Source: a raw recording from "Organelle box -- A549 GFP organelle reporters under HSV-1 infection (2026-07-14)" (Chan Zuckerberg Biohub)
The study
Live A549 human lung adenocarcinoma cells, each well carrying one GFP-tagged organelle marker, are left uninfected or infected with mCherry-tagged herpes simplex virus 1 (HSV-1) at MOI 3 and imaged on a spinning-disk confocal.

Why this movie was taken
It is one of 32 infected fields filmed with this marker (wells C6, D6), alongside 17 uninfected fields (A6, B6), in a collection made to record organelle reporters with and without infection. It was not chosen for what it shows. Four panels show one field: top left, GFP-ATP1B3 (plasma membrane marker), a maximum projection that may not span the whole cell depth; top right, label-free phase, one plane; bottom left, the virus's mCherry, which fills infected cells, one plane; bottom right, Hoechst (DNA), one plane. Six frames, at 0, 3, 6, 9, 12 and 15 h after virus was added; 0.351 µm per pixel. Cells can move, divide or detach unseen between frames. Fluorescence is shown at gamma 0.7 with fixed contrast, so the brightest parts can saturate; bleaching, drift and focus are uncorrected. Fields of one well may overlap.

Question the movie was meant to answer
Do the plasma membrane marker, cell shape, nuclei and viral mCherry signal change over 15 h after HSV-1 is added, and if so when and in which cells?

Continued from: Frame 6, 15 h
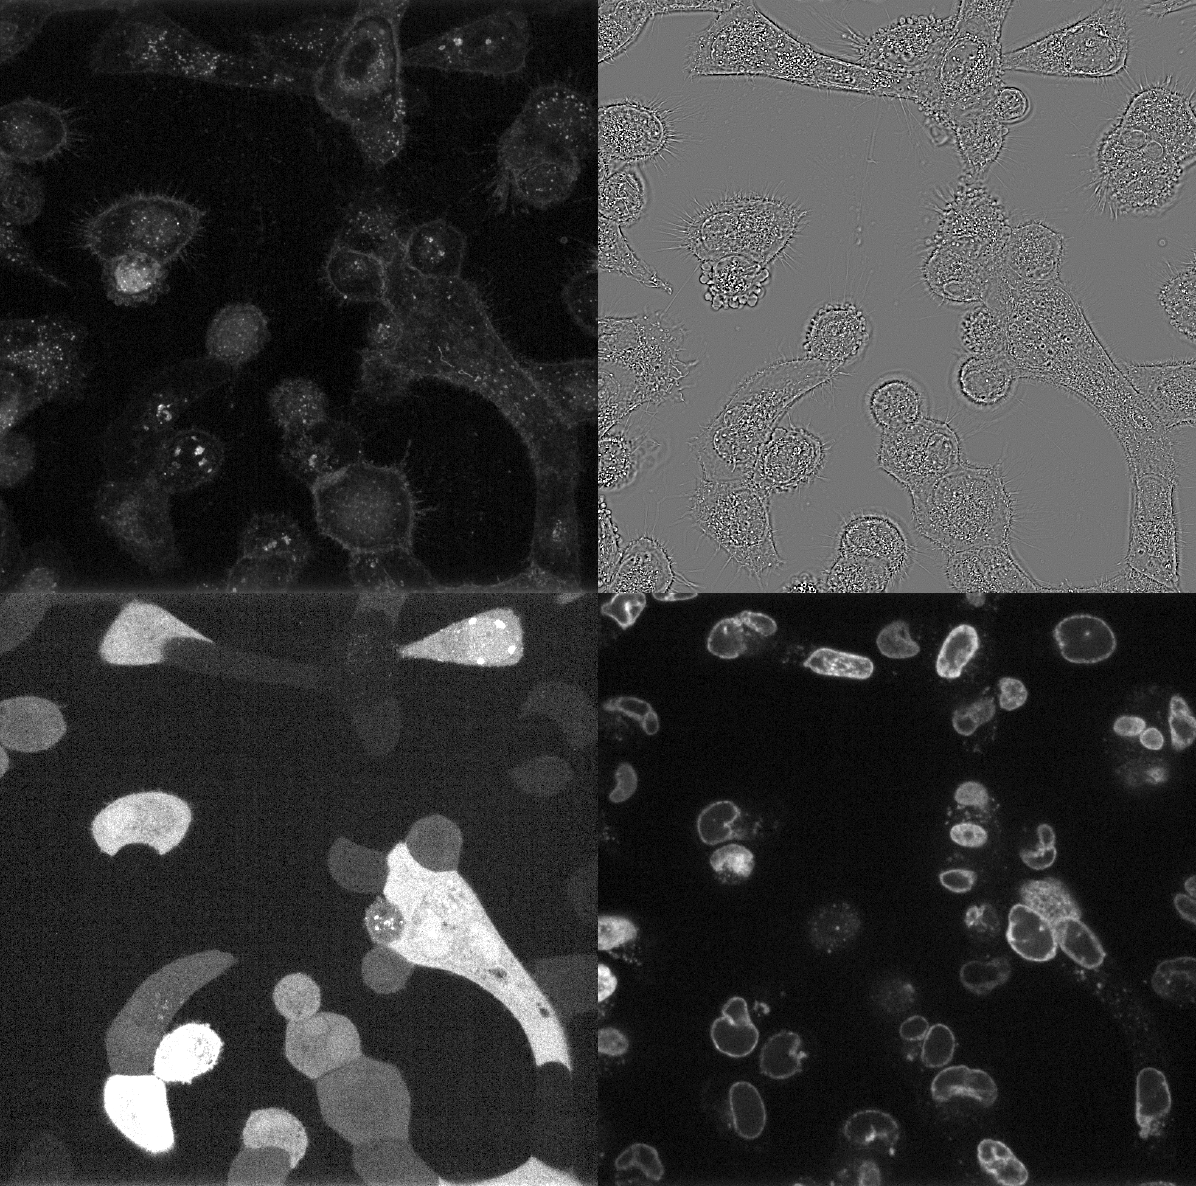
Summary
HSV-1 delivers its genome to A549 nuclei, where gene expression and DNA replication reorganise the host cell. At 0 h the cells formed a nearly confluent sheet, with GFP-ATP1B3, a Na,K-ATPase subunit, at surfaces, contacts and many perinuclear puncta. By 3 h some cells had retracted onto fibres without detectable mCherry. Viral mCherry appeared by 6 h in a minority, then rose from about eight outlines at 9 h to sixteen at 12 h and over twenty-five at 15 h. Asynchronous onset probably reflects dose, cell state and reporter delay; onset differs by over 3 h between cells even in infections set up to be synchronous (PMC5671993). Later infection from neighbours is also possible.

Cleared, DNA-rimmed nuclei rose from none at 3 h to about a fifth at 6 h and over 40% of measurable nuclei at 12–15 h, as expected if replication compartments push chromatin outward. Meanwhile the sheet broke into islands and strands, leaving about half the field bare. ATP1B3 fell to about a third of its starting signal over cell-covered area and gathered into coarse perinuclear puncta in several infected cells.

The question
Yes, all four features change, and the uninfected fields separate most of this from culture and imaging. Shape changes first, by 3 h around the gap, then broadly at 9–15 h, including mCherry-negative cells; three uninfected fields closed their gaps instead. mCherry is absent at 0 and 3 h, detectable at 6 h and in most cells by 15 h. Nuclear clearing is clear by 6 h and mostly follows expressors; uninfected fields stay at 0–4%, but sharper rims at 3 h are not specific. Early loss of bright ATP1B3 puncta also occurs without virus. From 6 h, however, uninfected signal nearly levels off, ending near 70% of its start, while infected fields keep falling, so bleaching alone doesn't explain the loss. It is not confined to mCherry-positive cells. Blocked host synthesis, degradation and rounding out of the imaged depth can't be separated. Two other infected fields behave alike. Three-hour gaps limit tracking, and the cause of the earliest retraction remains unproven.

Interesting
1. Some cells shrink before detectable mCherry: the brightest 6 h expressors had retracted by 3 h, and a right-hand pair by 12 h, one frame before signal. Incoming virion proteins such as vhs, or early viral proteins, may weaken adhesion; in fibroblasts HSV-1 lowers integrin-adhesion gene expression (PMC7925104). Moderate confidence in the order, low in the cause. Test with UV-inactivated virus, a vhs-null virus and an immediate-early reporter.

2. Between 6 and 9 h one mCherry outline grew about fourfold, to 2,000 µm², and came to fill a body with three nuclei, one hollow; another stayed granular at 15 h. An infected cell probably fused with less advanced neighbours, though fusion is not general, since most contacts keep sharp mCherry steps. Moderate confidence. Test with replication-compartment staining (ICP8), faster three-dimensional membrane imaging and a fusion-defective virus.

3. The blebbed, DNA-bright cell stayed mCherry-dark to 15 h while the cell touching it became strongly positive. Its nucleus was already irregular and its cytoplasm full of vesicles at 0 h, so it was probably failing before infection and unable to support expression. High confidence in the contrast, moderate in the explanation. Test with caspase reporters and viral-genome FISH.

